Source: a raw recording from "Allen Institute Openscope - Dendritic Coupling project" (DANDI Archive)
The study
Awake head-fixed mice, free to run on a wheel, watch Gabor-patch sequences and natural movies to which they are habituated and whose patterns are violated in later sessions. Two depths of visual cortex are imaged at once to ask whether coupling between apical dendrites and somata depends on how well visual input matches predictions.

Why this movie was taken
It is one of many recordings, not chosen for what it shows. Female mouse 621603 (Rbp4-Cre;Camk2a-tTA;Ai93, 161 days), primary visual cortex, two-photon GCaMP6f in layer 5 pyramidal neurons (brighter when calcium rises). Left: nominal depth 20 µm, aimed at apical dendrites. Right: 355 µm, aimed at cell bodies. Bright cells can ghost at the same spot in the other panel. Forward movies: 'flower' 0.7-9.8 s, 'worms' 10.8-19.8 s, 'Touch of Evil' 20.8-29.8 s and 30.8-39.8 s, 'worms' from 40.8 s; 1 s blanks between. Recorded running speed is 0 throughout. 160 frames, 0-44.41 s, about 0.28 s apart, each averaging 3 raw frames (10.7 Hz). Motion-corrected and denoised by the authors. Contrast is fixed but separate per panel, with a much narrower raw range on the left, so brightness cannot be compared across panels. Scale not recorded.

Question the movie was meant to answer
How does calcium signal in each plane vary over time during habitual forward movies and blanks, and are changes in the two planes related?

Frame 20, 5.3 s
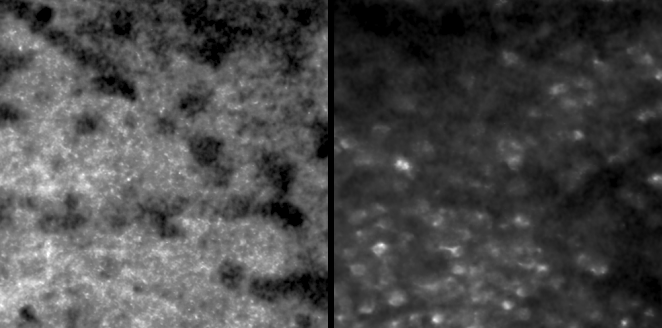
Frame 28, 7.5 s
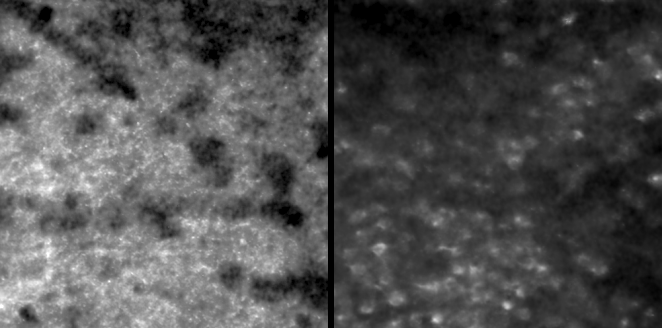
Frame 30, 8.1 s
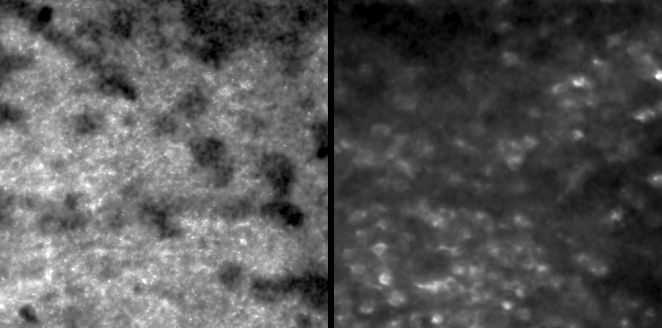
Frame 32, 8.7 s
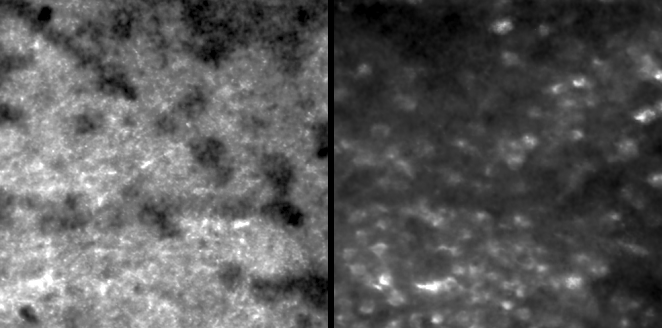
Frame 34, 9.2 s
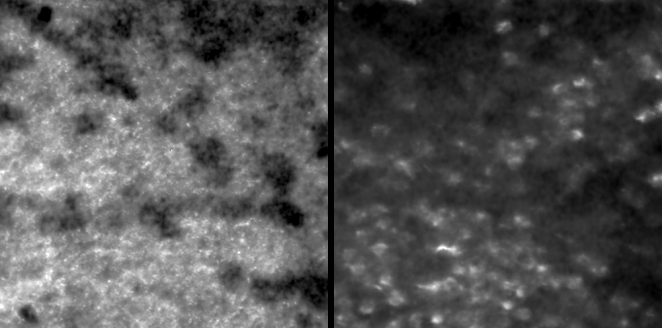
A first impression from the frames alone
An ordered layer 5 sequence recurs after the onsets of three differently named movies. Seen: several of the same somata light about 0.4-0.8 s after the onsets of 'flower' (1.1 s), 'worms' (11.2 s) and the second 'Touch of Evil' (31.6 s). The rounded end of the curved cell follows 2-4 s in, then a left-side soma at about 4.6 s. My notes found nearly the same order for twelve cells between 'flower' and the second 'Touch of Evil'. The onsets of the two 'worms' showings, and of the two 'Touch of Evil' showings, do not match. Knowledge: natural movies usually drive V1 cells at content-specific times. Inference: the cause may be time since onset, expectation learned during habituation, or replay of an internal sequence. A duller cause must be excluded first: the stimulus log may be offset or mislabelled, so that matching epochs actually showed the same clip.

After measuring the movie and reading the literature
Same neurons recur under different movie labels
In one mouse's visual cortex, many of the same deep-layer cells fire at the same moments in clips logged as different movies but not in two clips logged as the same movie, which most likely means the clip names are wrong for this stretch, although this could not be checked.

The decisive test, comparing clip identity with the raw stimulus file, could not be run. What follows is what the cells say.

Layer 5 cells in mouse visual cortex often fire at particular moments of a film. The first reader noticed the same cells at the same moments in clips with different names. The recurrence is real: of 51 cells active in at least two of five clips, 30 repeat within half a second of the same moment, where 13 are expected; 8 do so in three clips and 1 in four. Sliding short activity patterns over the recording, 14 of 17 best matches land on the equivalent time of another clip, and all 14 join differently named clips.

Strict order is less secure. Early rank order between 'flower' and the second 'Touch of Evil' is 0.93 over 17 cells, but mostly because an onset group precedes later cells; among six cells firing later in that window it is -0.13. Over the rest of the clip it is 0.51. So cells recur at matching times, but a finely ordered chain is not shown. The first 'Touch of Evil' matches nothing early, yet two cells firing 6-7 s into 'flower' fire again there.

The names do not predict the matches in this mouse. The two 'Touch of Evil' showings do not resemble each other, and the second 'worms' onset drives different cells: none of 71 early events from clips 1, 2 and 4 recurs there at the same phase. That rules out a simple clock from onset.

I infer that clips 1, 2 and 4, and perhaps 3, were one film under wrong names. Precisely timed responses of variable strength to a repeated clip are known (PMC8397750). In another mouse, 647715, the same method finds only 'worms' matching 'worms', 5 of 5 hits, so responses can be clip-specific and labels can be right; an error would not be dataset-wide. Mouse 621602 shows weak hits, 6 of 7 across names. 'Touch of Evil' showings fail to match in all three usable movies, so that clip may simply drive unreliable responses, which weakens the case for wrong names. Shared imagery, eye movements or a state-gated internal pattern remain possible; gaze was not recorded here.

Frame averaging and denoising blur timing but would not make chosen cells recur 10-30 s apart. It is one 44 s excerpt from one mouse. I found no paper on this dandiset and no report of cross-label matching. The practical value is a caution: verify movie names against the raw stimulus files before using them.

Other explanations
(a) Different clips sharing imagery or opening structure (about 15%). For: early matches link 1, 2, 4 while late ones link 1 and 3. Against: cell-specific matches spread over several seconds, and no same-label matches here.
(b) Internal or learned sequence, state-gated and clip-independent (about 10%). For: cross-label hits here and weakly in mouse 621602. Against: absent at onsets 3 and 5; absent across labels in mouse 647715; no strong match away from clip onsets.
(c) Plain time since onset or blank-to-movie response (about 4%). For: about half the shared early cells are onset cells. Against: 0 of 71 events transfer to epoch 5.
(d) Stereotyped eye movement, arousal or body movement (about 6%). Running is zero; no pupil or face data, so untested. Against: cell-specific timing; population mean removed in a check.
(e) Imaging, averaging, denoising or chance (about 3%). Averaging 3 frames limits timing to 0.28 s and denoising may smear onsets, but neither would make chosen cells recur 10-30 s apart; duplicated ROIs were removed. The 44 s excerpt gives one example only, and tests were many; one Gabor pair of ten reached p=0.011.

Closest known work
Nearest: PMC8397750 (opened): L2/3 V1 cells give sparse, precisely timed episodes to a repeated 30 s Touch of Evil clip, with unstable gain. Same: time-locked firing with cells dropping in and out. Differs: L2/3, one known clip, 30 repeats. Left as new: only that the matches here cross the logged clip names, which may be a labelling fault.
PMC10619982 (opened in part): movie fields in mouse visual areas and hippocampus; visual selectivity largely survives scrambling. No transfer between movies in the passages read.
PMC10849505 (opened in part): L2/3 V1 after multi-day sequence learning; timing and structured rest activity. Static sequences.
PMC13496207 (opened in part): elapsed time from ramp kinetics in visual and parietal L2/3 over 0.5-2.5 s; ramps, not a sparse sequence.
PMC8376248 (not opened, abstract): ensembles shared by spontaneous and evoked activity over weeks; no movie-timing claim in the abstract.

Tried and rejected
Slow-trace correlation was not decisive, so rise signals and events were used. Day-157 raw ROI correlation was a checkerboard from rolling bands, not fully removed by row medians. Main shallow plane: 3 matches vs 1.1, uninformative. Pair counts for epoch 5 have little power (expected 0-0.9). Fine ordering of later cells was tested and is not established. A simple clock from onset was rejected by epoch 5. My earlier statement of strict order was too strong and is narrowed; mouse 647715 was first judged uninformative, but the template test found same-label recurrence there.

